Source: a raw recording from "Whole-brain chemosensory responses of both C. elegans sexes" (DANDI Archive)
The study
Adult C. elegans hermaphrodites and males, a NeuroPAL strain with GCaMP6s in all neuronal nuclei, were held in the U-shaped trap of a microfluidic chip. Food, pheromone, odour, salt, osmotic and toxic cues were flowed past the nose in random order, each for 15 s followed by 45 s of buffer, to compare chemosensory responses across the brain between the sexes.

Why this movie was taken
It is one excerpt of one recording among many, not chosen for what it shows, and may be uneventful. One adult male (20220428_m5) receives 10 mM copper sulfate, a toxic cue, from 15.0 to 30.1 s, its first presentation in this recording; buffer flows before and after. Left panel: whole field, head on the right (nose up), tail on the left, mid-body out of view; green is GCaMP6s (brighter means more calcium), magenta a calcium-insensitive red marker of neuronal nuclei. Small specks along the body can be gut autofluorescence. Right panel: the same head enlarged 2x, GCaMP6s alone in gray. Spinning-disk confocal, maximum projection of 23 planes, so depth is lost; 160 frames over 59.77 s, about 0.38 s apart; 0.4 µm pixels (left panel). Contrast is fixed; motion and bleaching are uncorrected.

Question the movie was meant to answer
Does calcium in head or tail neuronal nuclei change around copper delivery or removal, and if so, where and when?

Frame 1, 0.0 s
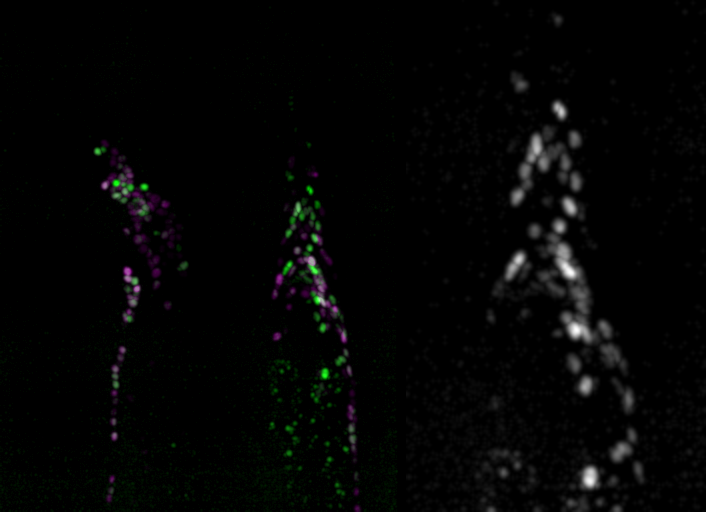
The nervous system of an adult male is sitting in buffer, 15 s before its first copper exposure, with calcium reported from the nuclei of neurons in the head and tail. In the head, neurons cluster in ganglia around the pharynx and nerve ring, and the ventral cord continues backward from them as a single file of nuclei. The tail holds a second dense group, enlarged in males by ray and other copulatory neurons, joined to the head by the cord.

In other work, copper is detected by amphid neurons, chiefly ASH with help from others such as ADL, whose endings reach the nose. Their depolarisation opens calcium channels, and synapses in the nerve ring pass the signal to interneurons and motor neurons that drive reversal. The tail could respond through phasmid sensory neurons, if copper reaches them, or through relayed activity.

At this moment GCaMP6s is uneven: a few head and tail nuclei are bright, while many tail and cord nuclei show mainly the calcium-insensitive marker. These cells may differ in resting calcium or simply in reporter expression; one frame cannot separate the two. The scattered specks behind the head are probably gut granules, not neurons. This is the baseline, with no cell identified by name.

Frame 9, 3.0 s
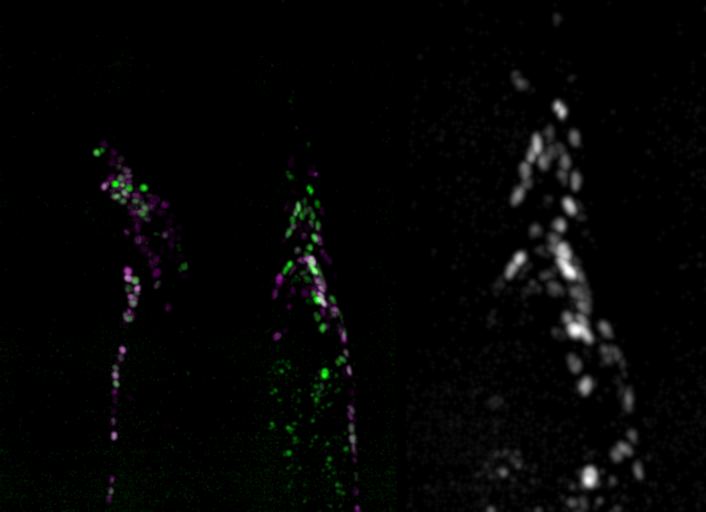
The male's nervous system shows no clear calcium event in the first 3 s in buffer, although several nuclei grow brighter as the animal settles into a slightly different depth. The nucleus directly in front of the bright cell on the cord side of the nerve ring, those around the brightest ganglion cell, and cord nuclei in both head and tail gain roughly 20 to 50% in GCaMP6s. Wherever the calcium-insensitive marker can be compared it rises too, and calcium entry alone cannot brighten that marker. The bright cells themselves, flanking the ring and in the tail, change by about 10% or less.

Many *C. elegans* neurons signal by graded changes in voltage and can hold a steady calcium level, and nuclear calcium tends to smooth brief events. The record therefore argues against large transients in the steady cells but not against small or very fast ones. It also leaves open whether the bright cells have high resting calcium or simply more reporter.

The trapped animal barely moves sideways, yet its nuclei do not stay at one depth. A copper response will have to show as GCaMP6s changing without the marker.

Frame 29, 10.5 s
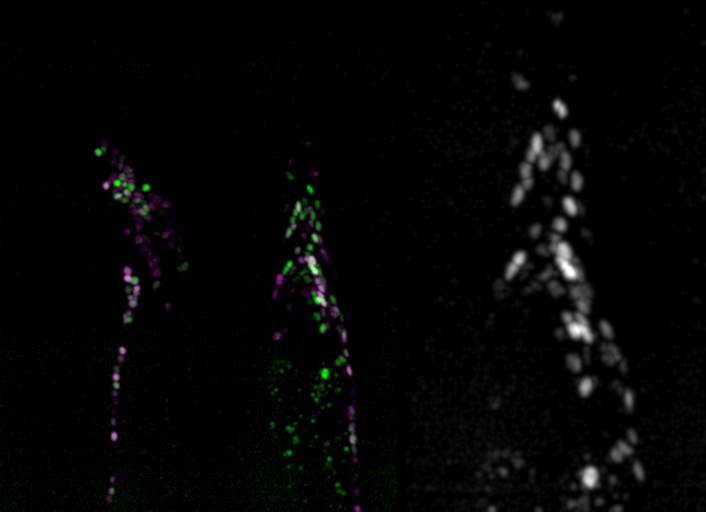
The male's nervous system settles into its steadiest state by about 8 s and stays there through 10.5 s, still in buffer, with no head or tail neuron making a sustained calcium change. The brightest nuclei beside the nerve ring, those in the ganglia behind it and the bright tail nuclei keep their GCaMP6s level. A few cord nuclei still gain about 10 to 25%, but the calcium-insensitive marker rises with them, so they are finishing the same small depth shift. Dim nuclei near the ring brighten and fade slightly between frames without a lasting direction.

Holding the same pattern for several seconds makes repeated large bursts an unlikely source of the bright cells' signal. Steady resting calcium or higher reporter expression remains the likelier explanation. The circuit also shows no sign of a spontaneous switch between forward and reverse command states, which in other whole-brain recordings changes many neurons together. A coordinated change after 15 s that spared the marker would therefore be easier to link to copper, though one presentation could not exclude coincidence.

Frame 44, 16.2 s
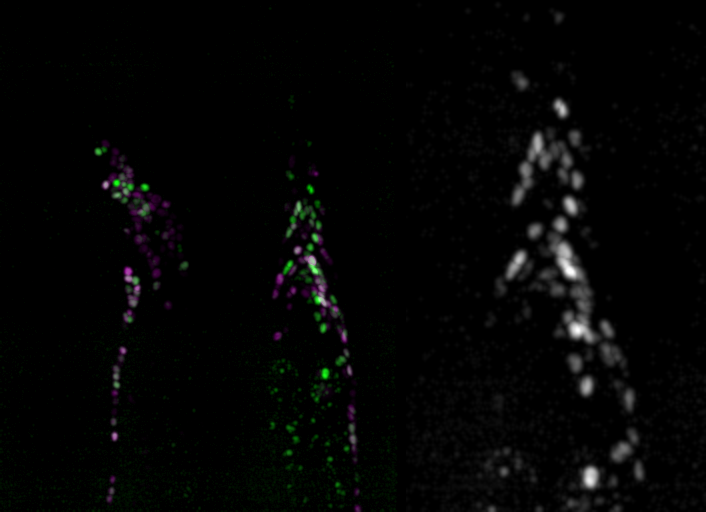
The male's head begins to shift in depth at about 13.5 s, 1 to 2 s before copper is scheduled, and this shift explains the brightening seen around onset. A round nucleus just ahead of the nerve ring, on the side away from the cord, nearly doubles in GCaMP6s by 16.2 s, and a faint nucleus lateral to the ganglia appears as well. In both, the calcium-insensitive marker rises about threefold over the same seconds. Calcium entry alone would not do that, so these nuclei are coming into the imaged depth rather than responding to copper. Their start before delivery points the same way.

At 15.8 s the head also steps sideways by about 0.2 µm, perhaps pushed by the flow switch. Cord nuclei at head and tail start to dim with their marker, as expected if the animal, or the focus, is moving.

The large bright cells around the ring and in the tail keep nearly the same GCaMP6s level, so no broad command-state change has begun. That does not count against copper sensing: the solution may still be reaching the nose, and nuclear calcium usually lags depolarisation.

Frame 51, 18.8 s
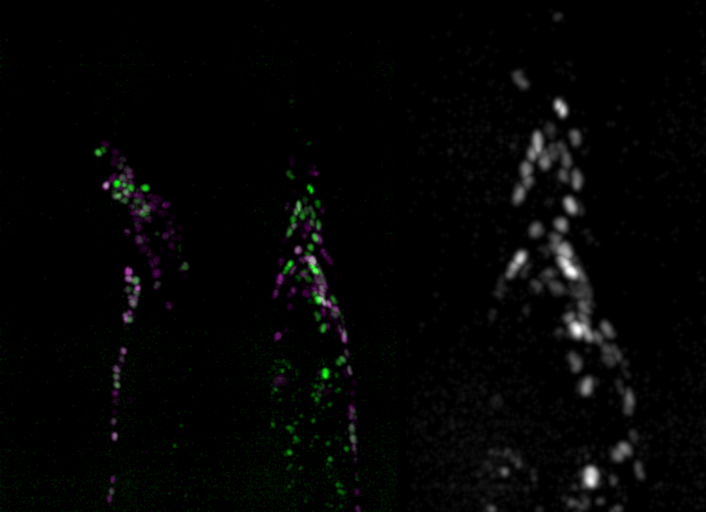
The male's nervous system still shows no copper response that can be separated from movement nearly 4 s into the scheduled delivery, but many nuclei are now changing together. Cord nuclei at head and tail, and nuclei in front of and beside the brightest ganglion cell, lose 10 to 30% of their GCaMP6s between 16.2 and 18.8 s. The calcium-insensitive marker falls in the same cells, so they are probably leaving the imaged depth rather than being inhibited. The faint lateral nucleus that came into view before delivery is fading again, and its marker fades with it.

The nucleus directly in front of the bright ring cell also loses about 10%. Its marker is too bright on this display to show a small loss, so a slight fall in calcium is not excluded there. The bright cells flanking the ring, the brightest ganglion cell and the bright tail nuclei change much less.

In other work, ASH shows a calcium transient to copper during a stimulus of about 3 s (PMC2996360). Here its signal may be delayed by fluid arrival, small in the nucleus, or hidden among overlapping and shifting cells, so the lack of a visible rise does not show that ASH failed to detect copper.

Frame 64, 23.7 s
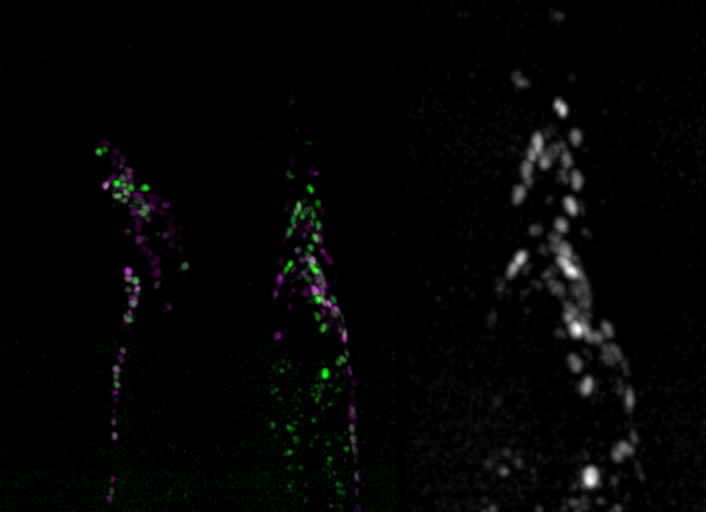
The male's nervous system shows no convincing calcium response to copper through 23.7 s, almost 9 s into the scheduled delivery, while the depth shift continues to dim nuclei along the cord side of the head. The nucleus in front of the bright ring cell falls to about half its baseline GCaMP6s, and those around the brightest ganglion cell to about half or two thirds. Their calcium-insensitive marker falls too, as it does in the dimming cord nuclei of the tail. Such a shared loss of both signals is what cells sliding out of the imaged depth produce; inhibition by copper would lower GCaMP6s alone. The round nucleus ahead of the ring fades for the same reason.

The front one of the paired bright cells on the side away from the cord is about 10% brighter from around 20 s, with a steady marker. It is the nearest thing to a rise, but it follows a small sideways step of the head and is barely above frame-to-frame noise.

Fluid delay of a second or two now looks a less likely explanation for the missing response, though the frames do not show when copper reached the nose. A small ASH signal could still be hidden among overlapping nuclei, or fail to recruit the reversal circuit in this restrained animal.

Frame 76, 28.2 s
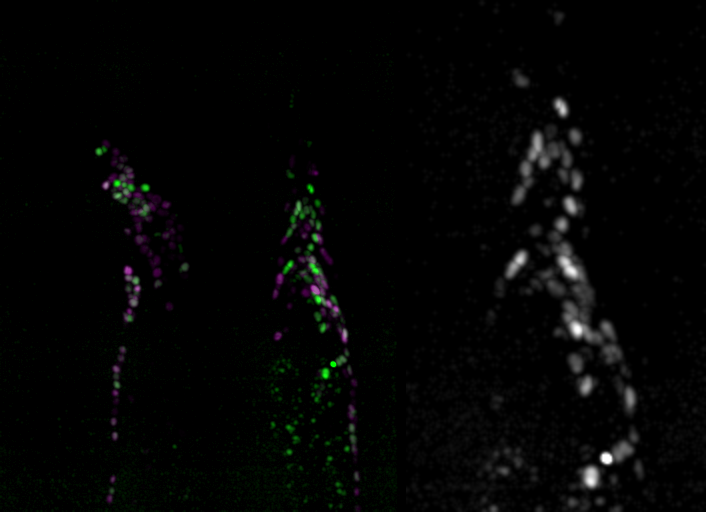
The male's head and tail neurons show no calcium response of their own through 28.2 s, 13 s into the scheduled copper delivery. Cord-side nuclei remain dim in both GCaMP6s and the calcium-insensitive marker. One forward cord nucleus has meanwhile gained about 20% in GCaMP6s since 23.7 s with a matching marker rise, so the depth shift brings some cells in as it takes others out.

One abrupt exception appears at 28.2 s: a small, round spot in the GCaMP6s channel behind the head ganglia, between the ventral cord and a bright body already there. It is absent in the preceding frame and is immediately among the brightest objects in the head.

A neuron firing strongly could in principle do this, but no nucleus was evident there before and the marker does not change. GCaMP6s in nuclei usually climbs over a second or more, so a jump from nothing to the top of the display within 0.38 s is far too steep. A detector event is the likeliest source; an autofluorescent gut particle moving into view is possible. Neighbouring cord nuclei, the nerve ring and the tail do not change with the spot, so no circuit-wide response accompanies it.

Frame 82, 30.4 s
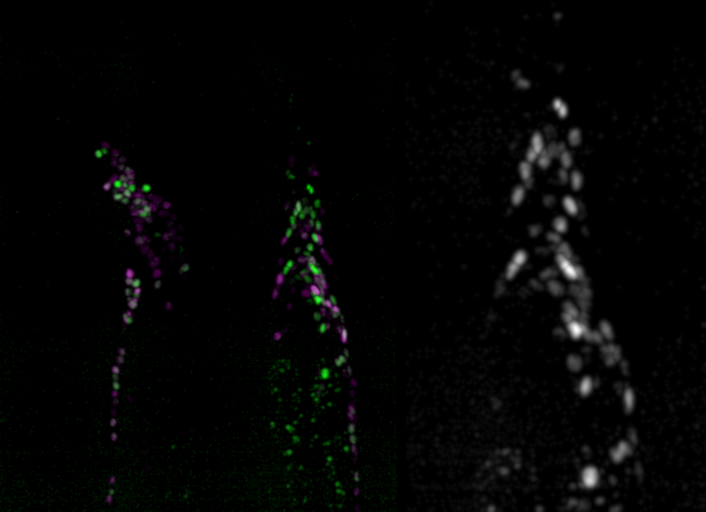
The male's neurons complete the scheduled copper pulse without a convincing calcium response, and buffer has been due for only about 0.3 s at 30.4 s. The bright spot beside the ventral cord was not a neuronal calcium transient: it is gone by 28.6 s, one frame after it appeared. GCaMP6s takes around a second or more to release calcium and dim, so even a brief burst should have left a fading nucleus there. A detector event fits best.

One medium-bright nucleus in the ganglia behind the nerve ring looks rounder and slightly dimmer from about 29.7 s. Its calcium-insensitive marker dims as well, so a change in depth or overlap is the better reading. The nuclei around the brightest ganglion cell and along the cord are still losing both signals together.

The front bright cell on the side away from the cord had been about 10% brighter in GCaMP6s during most of the pulse. It drops back at 30.4 s, in the same frame in which the head steps sideways. Calcium clearance would take longer, so that modest rise was probably a change in how the cell was sampled. Any copper signal was therefore weak or hidden among overlapping nuclei; a response to removal could still follow.

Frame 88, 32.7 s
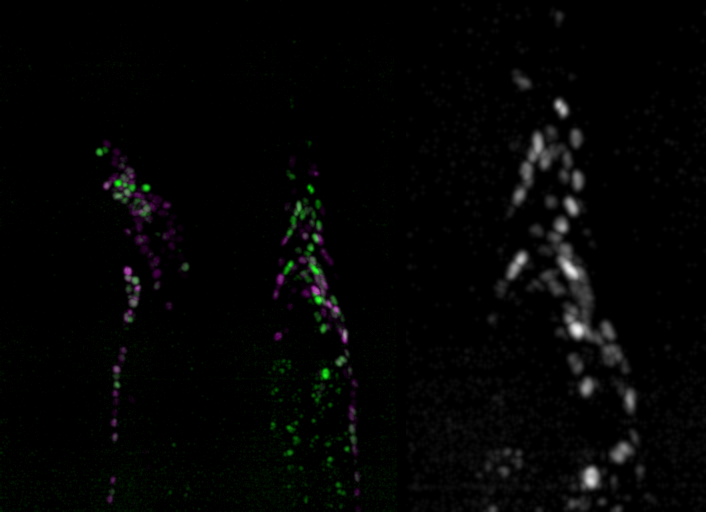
The male's nervous system shows no clear response to copper removal through 32.7 s, about 2.6 s after the scheduled switch to buffer. In other work, ASH can give a second calcium rise when some repellents are withdrawn. Here no head nucleus rises and stays up, and the bright cells flanking the nerve ring, the ventral cord and the tail keep their GCaMP6s levels.

The medium-bright ganglion nucleus noted at 30.4 s turns narrow, then round, then narrow again. The group just in front of the brightest ganglion cell likewise looks thinner at 31.2 s, fuller by 32.0 s and thinner again at 32.7 s. Such quick reversals, together with a very small shift of the head, favour slight movement changing how the nuclei overlap, which weakens the earlier possibility of falling calcium. A removal response could still be delayed by fluid exchange or hidden among overlapping cells.

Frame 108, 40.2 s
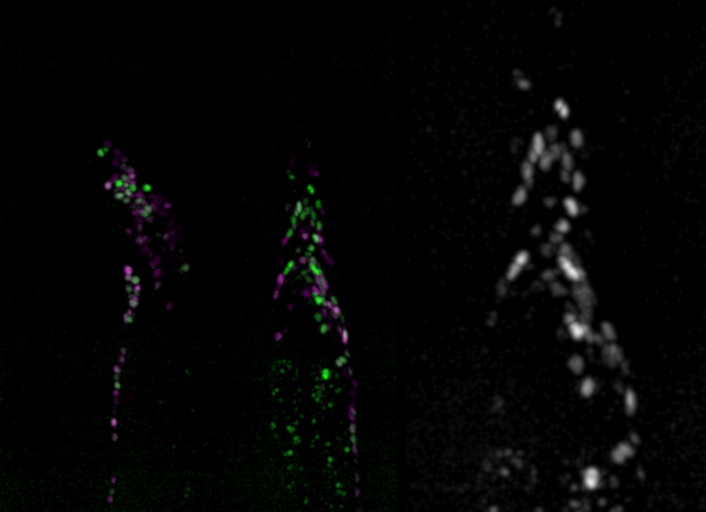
The male's nervous system shows no calcium rise to copper removal through 40.2 s, about 10 s after the scheduled return to buffer. The animal is now near its greatest depth displacement. The nucleus in front of the bright ring cell stays at about a third of its baseline GCaMP6s, as do several cord nuclei at head and tail, and their calcium-insensitive marker is just as low. A small nucleus farther forward, on the midline ahead of the ring, brightens steadily over these seconds, and its marker brightens with it, so it is coming into view rather than becoming active.

The paired bright cells flanking the ring and the brightest ganglion cell keep most of their level. The ganglion cell ends slightly dimmer, a change too small to separate from motion or bleaching. The faint outermost nucleus beside the ring comes and goes as before.

Ten seconds should allow for both fluid exchange and the slow nuclear signal, so a delayed, strong removal response now looks unlikely. A weak one in overlapping amphid neurons remains possible. With no coordinated change that spares the marker, there is still no sign of a reversal command state; copper input, if it reached ASH, probably did not recruit that circuit strongly.

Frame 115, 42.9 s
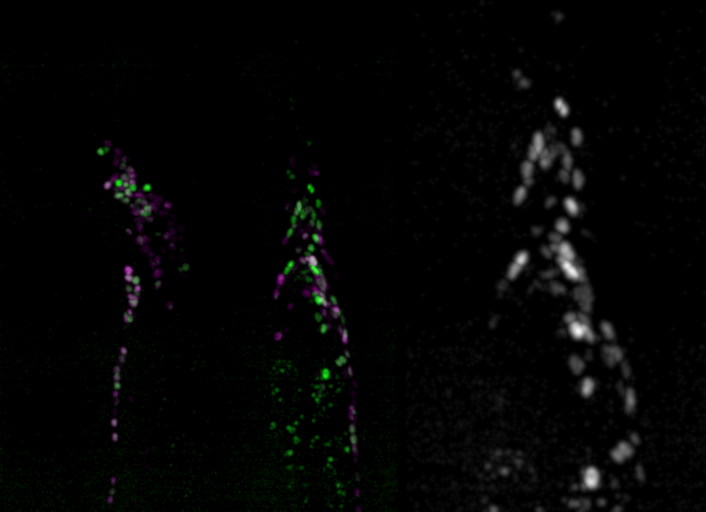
The male's head and tail begin to slide back toward their earlier depth at about 41 s, and nuclei that had been lost from view return together. The most striking is the nucleus directly in front of the bright cell on the cord side of the nerve ring, which climbs from about a third to more than four fifths of its baseline GCaMP6s by 42.9 s. By itself that graded climb would look like calcium entry during depolarisation. The calcium-insensitive marker in the same nucleus rises just as steeply, however, so the return of the cell to the imaged depth explains it.

Other cells support this. Nuclei beside the brightest ganglion cell brighten in both signals, as do cord nuclei in the tail, which no local head circuit would link to the ring. A forward cord nucleus moves the opposite way, losing about a quarter of both signals.

The rise starts 11 s after the scheduled end of copper, and nothing here shows a late response to its removal. The bright cells flanking the ring change little, so no broad state switch is visible. A small calcium change beneath the movement cannot be excluded.

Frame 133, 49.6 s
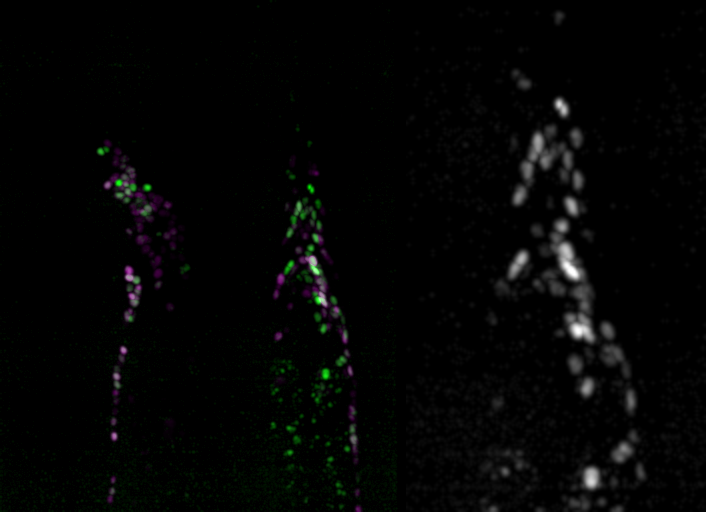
The male's nervous system continues to return to its earlier position, and by 49.6 s the cord-side head nuclei look much as they did before copper. The nucleus in front of the bright ring cell reaches its former GCaMP6s level soon after 42.9 s and stays there. Nuclei in front of and on the cord side of the brightest ganglion cell brighten from about 42 to 44 s and are clear by 46.2 s. In each, the calcium-insensitive marker recovers on a similar course, so this is cells re-entering the imaged depth, not two neurons switching on.

Holding a plateau for nearly 7 s would fit sustained depolarisation, but it fits a body that has come to rest just as well, and only the second explains the marker. A faint midline nucleus ahead of the ring fades in both signals over the same seconds, as a cell leaving the imaged depth would. Cord nuclei in the tail recover by about half again with their marker.

The bright cells flanking the ring and the bright tail nuclei stay near their earlier levels. No calcium change more than 11 s after copper can be separated from this movement.

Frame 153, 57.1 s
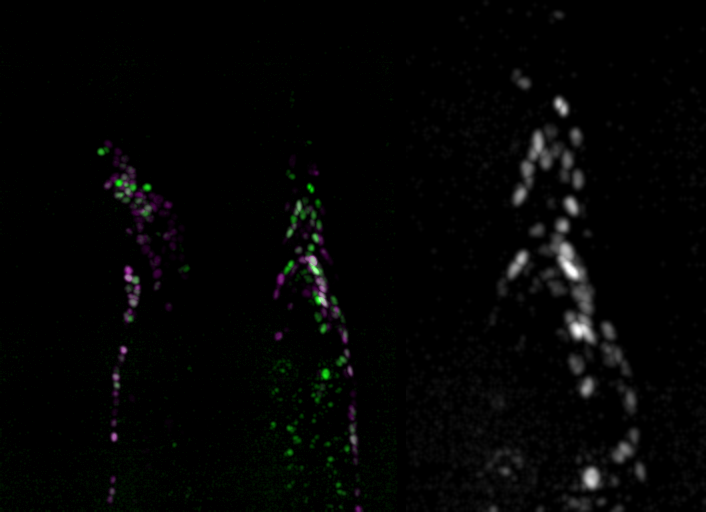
The male's nervous system is steady again through 57.1 s, close to its state before copper. The nucleus in front of the bright ring cell keeps its recovered GCaMP6s level, and its neighbour on the cord side of the brightest ganglion cell also holds. Their calcium-insensitive marker is steady too. These cells are back at their usual resting signal, and their persistence needs no maintained depolarisation to explain it.

A few nuclei are still completing the return. One in the ganglia in front of the brightest ganglion cell gains another fifth in GCaMP6s, and a faint nucleus ahead of the ring, on the side away from the cord, looks clearer at the end. Both gain marker as well, so neither counts as a response. The outermost faint cells change shape back and forth, as slight movement would cause.

The tail's bright nuclei hold nearly steady. Some 27 s after copper ended, no neuron shows a calcium level that differs convincingly from its baseline, so any copper effect was either weak and brief or not visible in this projection.

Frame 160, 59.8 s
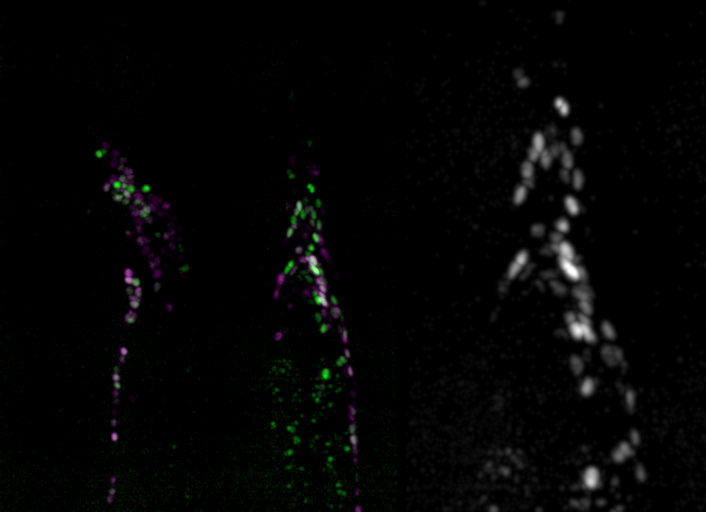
The male's nervous system ends the recording near its starting state, in buffer and without a new response. The nucleus in front of the bright ring cell and the one beside the brightest ganglion cell hold the levels they regained through 59.8 s, with their calcium-insensitive marker still high, so they are resting in view rather than newly active.

A very faint nucleus next to the brightest ganglion cell, on the side away from the cord, shows slightly from about 58.6 s, too weakly to count. The round nucleus ahead of the ring brightens a little more, again with its marker. The tail shifts a little at the end and its nuclei move together, so small differences there reflect posture rather than calcium.

Overall, this male shows no convincing calcium change at copper onset or removal in head or tail. The large, shared dimming and return of cord-side nuclei followed the marker and began before delivery, so it reports a depth shift of the animal or the focus. A hidden ASH response cannot be excluded; identified cells, tracking in the full volumes and repeated trials would be needed to find it.

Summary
In other work, copper raises calcium in amphid ASH neurons (PMC2996360), which pass the signal through nerve-ring synapses to interneurons that drive reversal. In this male the bright cells flanking the nerve ring, the brightest ganglion cell and most bright tail nuclei stayed within about 20% of baseline for 59.8 s. Many other nuclei dimmed and came back together. The nucleus in front of the bright ring cell fell to about a third of its GCaMP6s between 15 and 40 s and recovered between 41 and 43 s. Nuclei around the brightest ganglion cell and along the cord, in tail as well as head, did much the same, some more slowly. The calcium-insensitive marker fell and rose with them, and other nuclei brightened in both signals. This pattern reports cells leaving and re-entering the imaged depth, not inhibition followed by activation. The shift began at about 13.5 s, before copper was due. The one-frame spot at 28.2 s was not a neuronal transient.

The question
No head or tail neuron shows a convincing calcium change at copper delivery or removal. The large changes in GCaMP6s are shared with the marker. Two small ones are not clearly shared. The front bright cell on the side away from the cord was about 10% brighter during most of copper, but it dropped back at 30.4 s in the same frame in which the head stepped sideways. One of the brightest tail nuclei was about 10% dimmer during copper and mostly regained that level after removal, while the tail also shifted. Both are too small to separate from movement. A small or hidden ASH response remains possible, because nuclei overlap in the projection and one presentation cannot exclude coincidence. In the nucleus in front of the bright ring cell, GCaMP6s began to fall before any marker loss was visible, but its marker was at the top of the display until about 22 s, so a modest true fall there is also open.

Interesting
1. The depth shift starts 1 to 2 s before scheduled copper, and the head also steps sideways at 15.8, 30.4 and 32.7 s, close to the flow switches. Slow marker changes also occur in two other males given copper and, with buffer alone, in a hermaphrodite, though less strongly, so copper is not needed for them. Flow pressure, the animal's own movement or focus drift could each contribute. Confidence that the dimming is not calcium is high; confidence in its mechanical cause is low. Tracking in the full volumes with a GCaMP-to-marker ratio, an approach used to remove motion artefacts (PMC9518861), would test it.

2. The weak tail dip has the sign expected of phasmid neurons PHA and PHB, whose calcium falls in copper and rises on its removal in other work (PMC5307315). Two neighbours dip by several percent at the same time, one with its marker, which favours movement. Confidence is low. NeuroPAL identities and repeated trials would decide.

3. No broad state switch appears in a minute, although in other whole-brain recordings many neurons change together during command-state switches. This male may be in a long-lasting state, or restraint may damp such switching. Confidence is moderate for the bright cells and low for cells lost from view. Longer recordings with identified AVA and AVB would test it.

